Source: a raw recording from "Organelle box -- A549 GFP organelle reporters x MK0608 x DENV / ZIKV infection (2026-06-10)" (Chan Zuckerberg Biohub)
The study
Live human lung adenocarcinoma cells (A549), each well carrying one GFP organelle marker and one mCherry virus reporter, are filmed uninfected or infected with dengue or Zika virus, with MK-0608 (an inhibitor of viral genome replication) or its solvent, DMSO.

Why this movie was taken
It is one of 16 fields of well C6 (Zika virus, DMSO), part of a collection comparing infection and drug arms; it was not chosen for what it shows. Top left: GFP-G3BP1, a stress granule marker. Top right: label-free phase, one plane. Bottom left: mCherry pAL17, a Zika translocation sensor; from general knowledge, such sensors are anchored in the endoplasmic reticulum and are built to move to the nucleus when cut by viral protease. Bottom right: merge, GFP green, mCherry magenta. Spinning-disk confocal, 0.352 µm per pixel. Only 4 frames, at 0, 6, 12 and 18 h after the first; filming began a few hours after virus addition (exact time and dose not given). Cells may move, divide or detach between frames. GFP is a maximum projection, perhaps not spanning full cell depth. Contrast is fixed, gamma 0.7; bright parts can saturate. Bleaching, drift and focus are uncorrected.

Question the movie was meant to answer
Do the distributions of G3BP1 and the Zika sensor, and the cells' appearance, change over 18 h in Zika-exposed cells without the drug, and if so when and in which cells?

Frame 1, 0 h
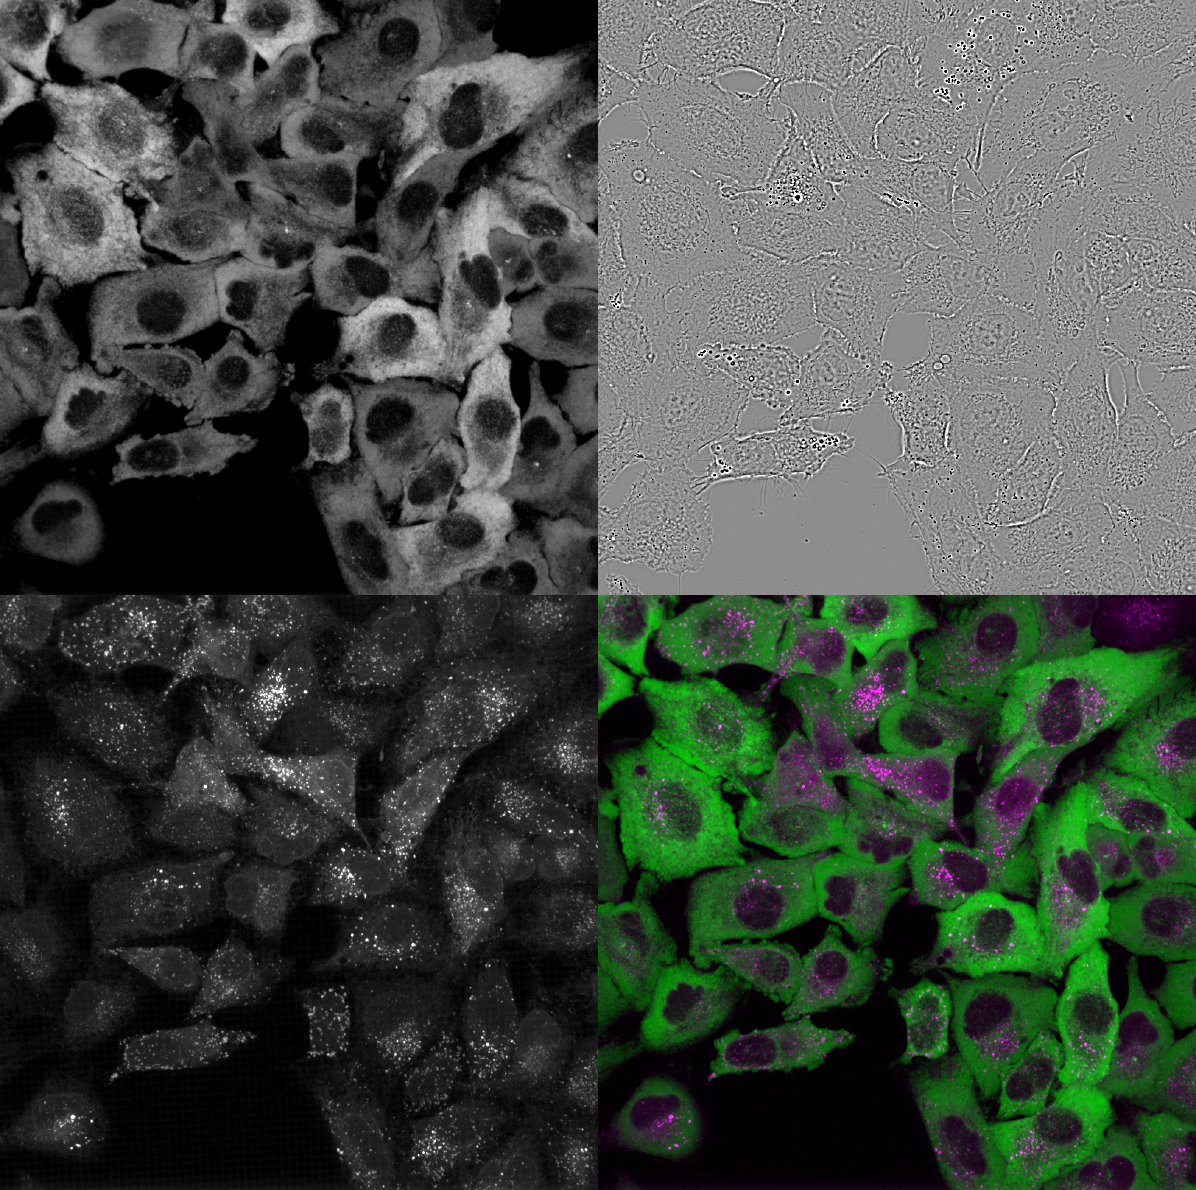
These A549 epithelial cells carry two reporters of Zika infection. G3BP1 is an RNA-binding protein, normally dispersed in the cytoplasm. When stress halts translation, it condenses with stalled mRNAs into stress granules. Zika translates and replicates its RNA at the endoplasmic reticulum, and in other studies flaviviruses often suppress these granules, so diffuse G3BP1 alone does not mean a cell is uninfected. The sensor tests for viral protease: cleavage should free mCherry from the ER to enter the nucleus. With only DMSO present, viral replication is not blocked.

At this first time point, a few hours after virus addition, the cells show no widespread stress response. G3BP1 fills the cytoplasm and is largely excluded from the nuclei, with only rare small foci; its level varies between cells, probably through uneven expression. The sensor forms a dim cytoplasmic haze plus many puncta, often clustered beside the nucleus. These may be lysosomes, where acid-resistant mCherry can accumulate, or aggregates. No nucleus stands out clearly above its cytoplasm, although a few high-expressing cells have diffuse signal that partly overlies the nucleus, so early cleavage there cannot be excluded. Most cells are spread and attached around a cell-free gap. A few are narrow or contain many refractile vesicles or droplets, a baseline variation not yet attributable to Zika.

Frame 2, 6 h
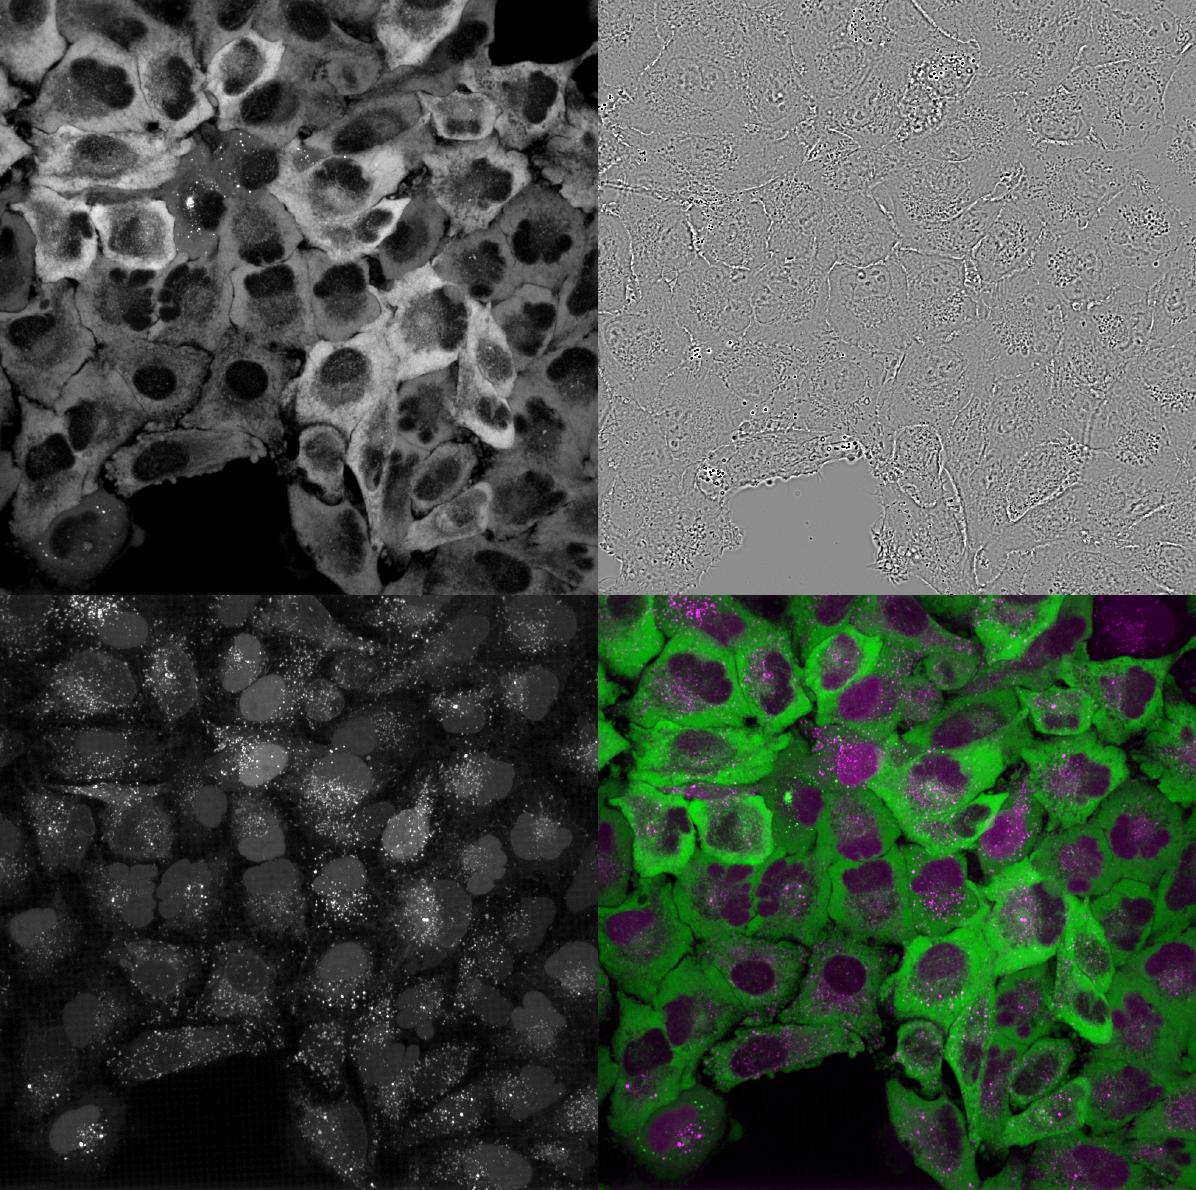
Viral protease is probably now active in many of these cells: the Zika sensor has entered their nuclei as smooth, even signal, strongest in a few cells near the upper centre. The median nucleus has gone from matching the nearby cytoplasm to nearly twice its level. This fits cleavage freeing mCherry from the ER. Infection looks uneven, as several cells bordering the gap keep rounder nuclei with no clear nuclear sensor.

Many sensor-positive cells also have lobed nuclei, pushed aside or indented by a rounded, grainy perinuclear region where G3BP1 is dimmer than in the outer cytoplasm. Zika remodels perinuclear ER into replication sites, but this shape cannot be read as that: some nuclei were already lobed at 0 h, and uninfected cells of this line show the same lobes around a similar grainy region.

G3BP1 stays diffuse in most sensor-positive cells, consistent with viral suppression of stress granules but not proof of it. A few, including two dim neighbours and the cell at the gap's edge, now hold bright G3BP1 foci, which could be stress granules or other RNA-protein bodies. The gap-edge cell's diffuse G3BP1 has fallen to roughly half its 0 h level, so there the dimness came with condensation. The layer remains attached, without widespread cell loss.

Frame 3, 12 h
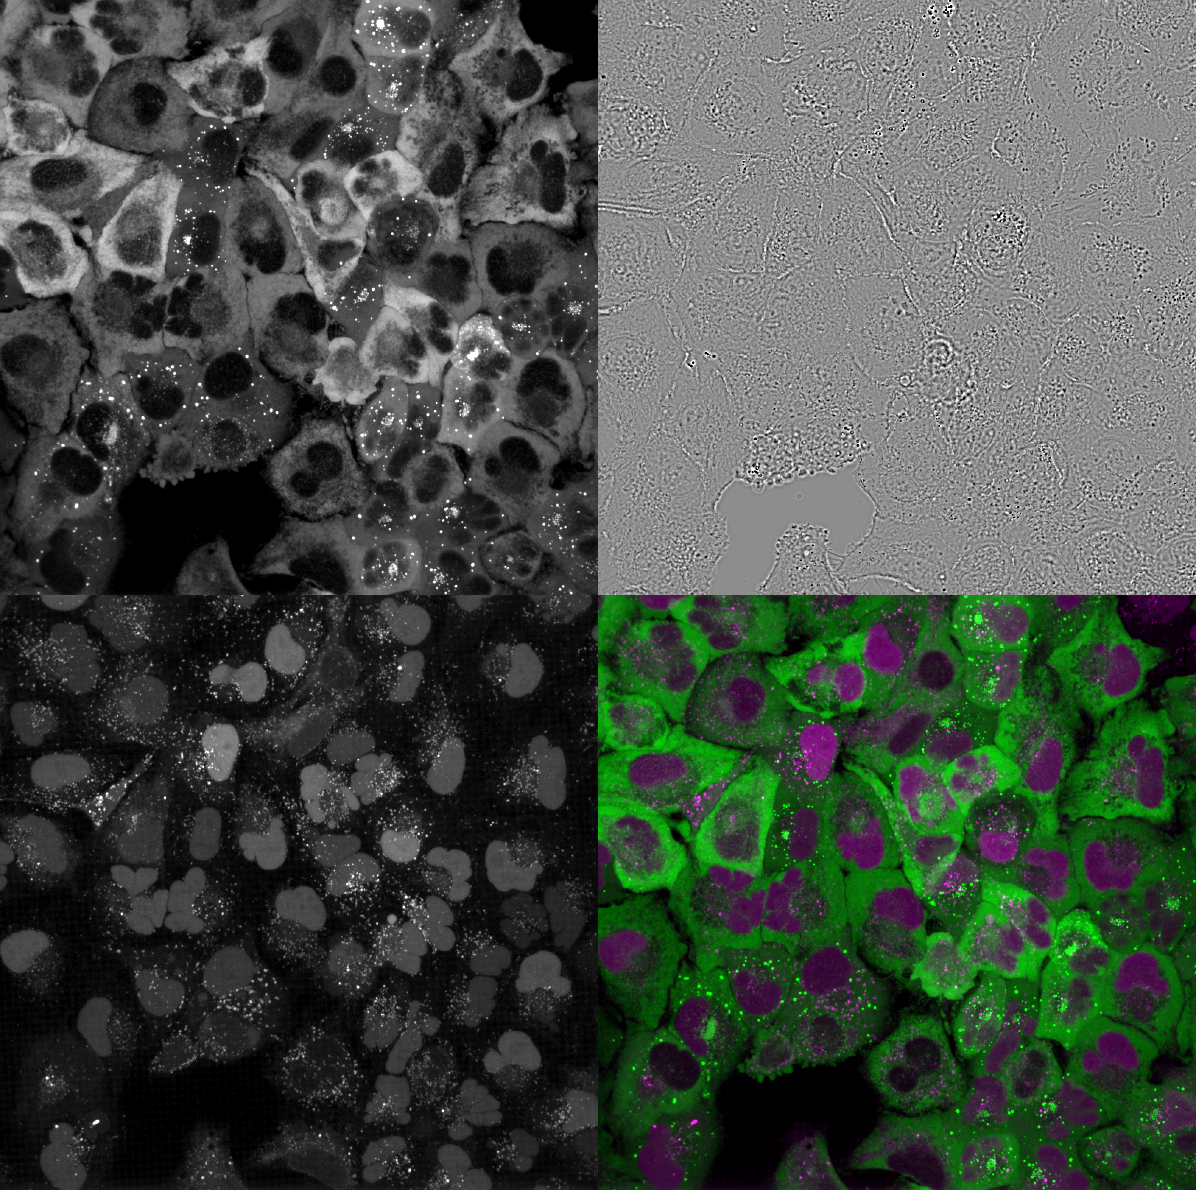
Infection has probably advanced through most of the layer: nuclear sensor is clearer and more widespread, with much less cytoplasmic haze, consistent with continued protease cleavage. The two round-nucleus cells above the gap, still without clear nuclear sensor at 6 h, now have it.

The larger change is in G3BP1, which has condensed into foci in many more cells, notably those two, their neighbours and a group right of the gap. Most have sensor-positive nuclei, so viral suppression of condensation is incomplete. By contrast, several cells bordering the gap that lack nuclear sensor, including a binucleate one, keep grainy, diffuse G3BP1 without clear foci, so condensation here goes with infection. Viral double-stranded RNA is the likely trigger, but its route is open. Zika activates PKR in A549, although one study found no translation arrest (PMC10653888). RNase L makes small, round G3BP1 bodies in A549 given synthetic double-stranded RNA (PMC7008361). The foci could be either type.

Some foci scatter through the cytoplasm; others cluster beside the nucleus. The adjoining pair with lobed nuclei stays diffuse despite nuclear sensor, so cleavage does not immediately bring condensation. One bright cell has rounded up and the gap's edge is granular and blebbing, but the layer remains largely attached.

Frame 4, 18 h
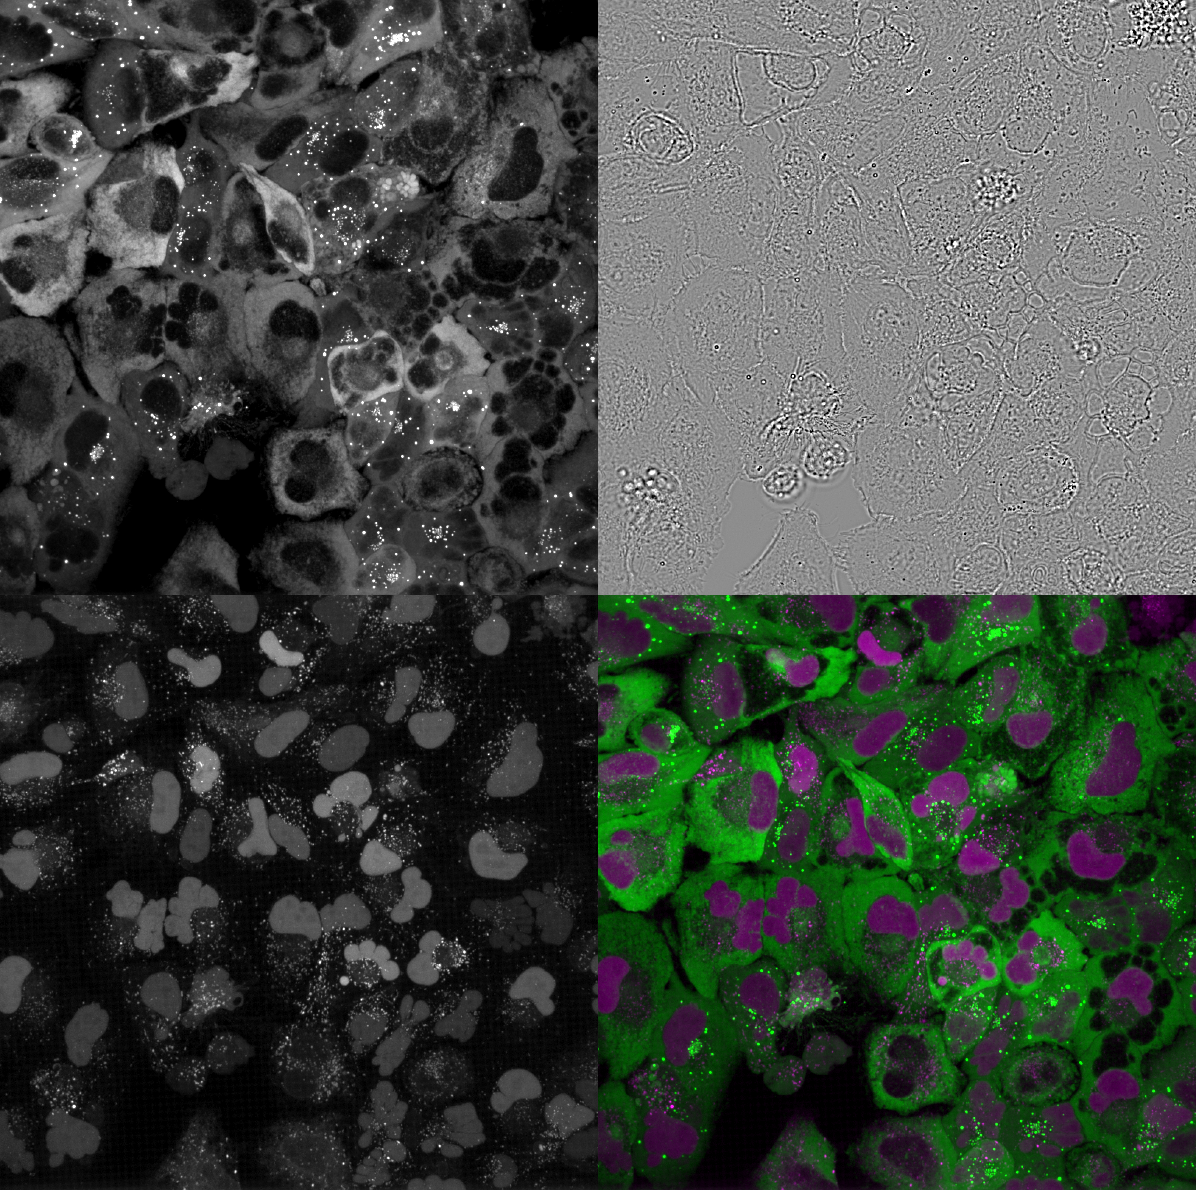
Infection now appears to be damaging cells. Several on the right, and one near the top, have filled with large, smooth-edged vacuoles around the nucleus, absent at 12 h. These spaces exclude G3BP1 and the sensor, while the adjacent nuclei are sensor-positive, so they are not nuclear lobes. They are probably swollen ER, as in the paraptosis-like death reported for Zika (PMC6971992), but swollen endosomes or lysosomes would look similar.

Above the gap, one of the two late-converting cells has apparently collapsed: it no longer has a distinct round nucleus, diffuse sensor and G3BP1 foci are packed together in a shrunken remnant, and fine strands like retraction fibres trail from it. Next to it, two rounded, refractile bodies about 15 µm across, with dim diffuse G3BP1 and no foci, protrude into the gap; they probably come from the blebbing edge cells seen at 12 h. This suggests detachment or death by another route, perhaps apoptosis.

The most vacuolated cells have few foci, so condensation is not required for vacuolation. Elsewhere foci persist, many clustered beside nuclei, whereas the lobed-nucleus pair remains diffuse. The binucleate cell right of the gap and some of its neighbours still lack clear nuclear sensor, clear foci or large vacuoles, so they may be uninfected or lagging.

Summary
Zika makes its proteins and copies its RNA at the ER. The sensor reports viral protease by releasing mCherry into the nucleus, while G3BP1 reports RNA-protein condensation, often linked to halted translation. At 0 h, the sensor was a cytoplasmic haze with puncta, and G3BP1 was almost entirely diffuse. By 6 h, many nuclei held sensor, but few cells had G3BP1 foci. Lobed nuclei around a grainy perinuclear region were common, but uninfected cells show them too. By 12 h, nuclear sensor was clearer and more widespread, and foci had appeared in many cells, probably after sensing of viral RNA through PKR, RNase L or both. By 18 h, several cells, mostly on the right, had large perinuclear vacuoles, and one cell at the gap had apparently collapsed beside two rounded bodies, while most cells stayed attached. Protease activity therefore generally appeared before widespread condensation, and gross damage came last, but individual cells differed: some sensor-positive cells never showed foci at any sampled time.

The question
Largely answered. All three readouts change. Sensor becomes nuclear in many cells between 0 and 6 h and in most by 12 h, including two late cells above the gap; the median ratio of nuclear to nearby cytoplasmic signal goes from about 1 to 2, 5 and 8. Bright G3BP1 foci number about 7, 16, 240 and 300 in the field at 0, 6, 12 and 18 h, mainly in sensor-positive cells. Large vacuoles and apparent collapse appear at 18 h. The binucleate cell beside the gap and some neighbours lack clear nuclear sensor in the later frames. Six-hour gaps blur onset and identity. Companion fields support a viral cause: two uninfected fields, one with DMSO and one with MK-0608, kept a ratio near 1 and showed no comparable rise in foci or large vacuoles. One Zika field with MK-0608 showed the same sequence later and weaker, with nuclear sensor in some cells at 12 h, a few cells with foci at 18 h and no large vacuoles. Another DMSO field of this infected well repeats the sensor and foci changes. These are single fields from few wells, so they are comparisons rather than replicates.

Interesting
1. Foci and large vacuoles largely separate at 18 h: the most vacuolated cells hold few foci. Infected cells may follow different damage routes, or foci may dissolve before vacuolation. Confidence is moderate for the pattern, low for the cause. Filming every 15 minutes with ER and lysosome markers would distinguish these.

2. At 6 h, foci appear in some dim-G3BP1 cells while many bright cells stay diffuse, although overexpressed G3BP1 usually promotes granules. In the gap-edge cell, diffuse G3BP1 had roughly halved since 0 h, so dimness may accompany condensation rather than precede it, through recruitment into foci, reduced synthesis or a change in cell shape. Confidence is low, from one traceable cell. Filming total and diffuse G3BP1 per cell every 15 minutes, with puromycin labelling of translation, would test this.

3. Many foci cluster beside nuclei at 12 and 18 h. This is where replication sites, but also centrosome and Golgi, are expected, and no marker here separates them. G3BP1 has been found in Zika replication complexes (PMC6613768), so it could be gathering at viral RNA, or the foci could be excluded from elsewhere. Confidence is moderate for clustering, low for its meaning. Staining for dsRNA, NS3 and eIF3, in PKR- and RNase L-knockout cells, would identify the bodies and their trigger.

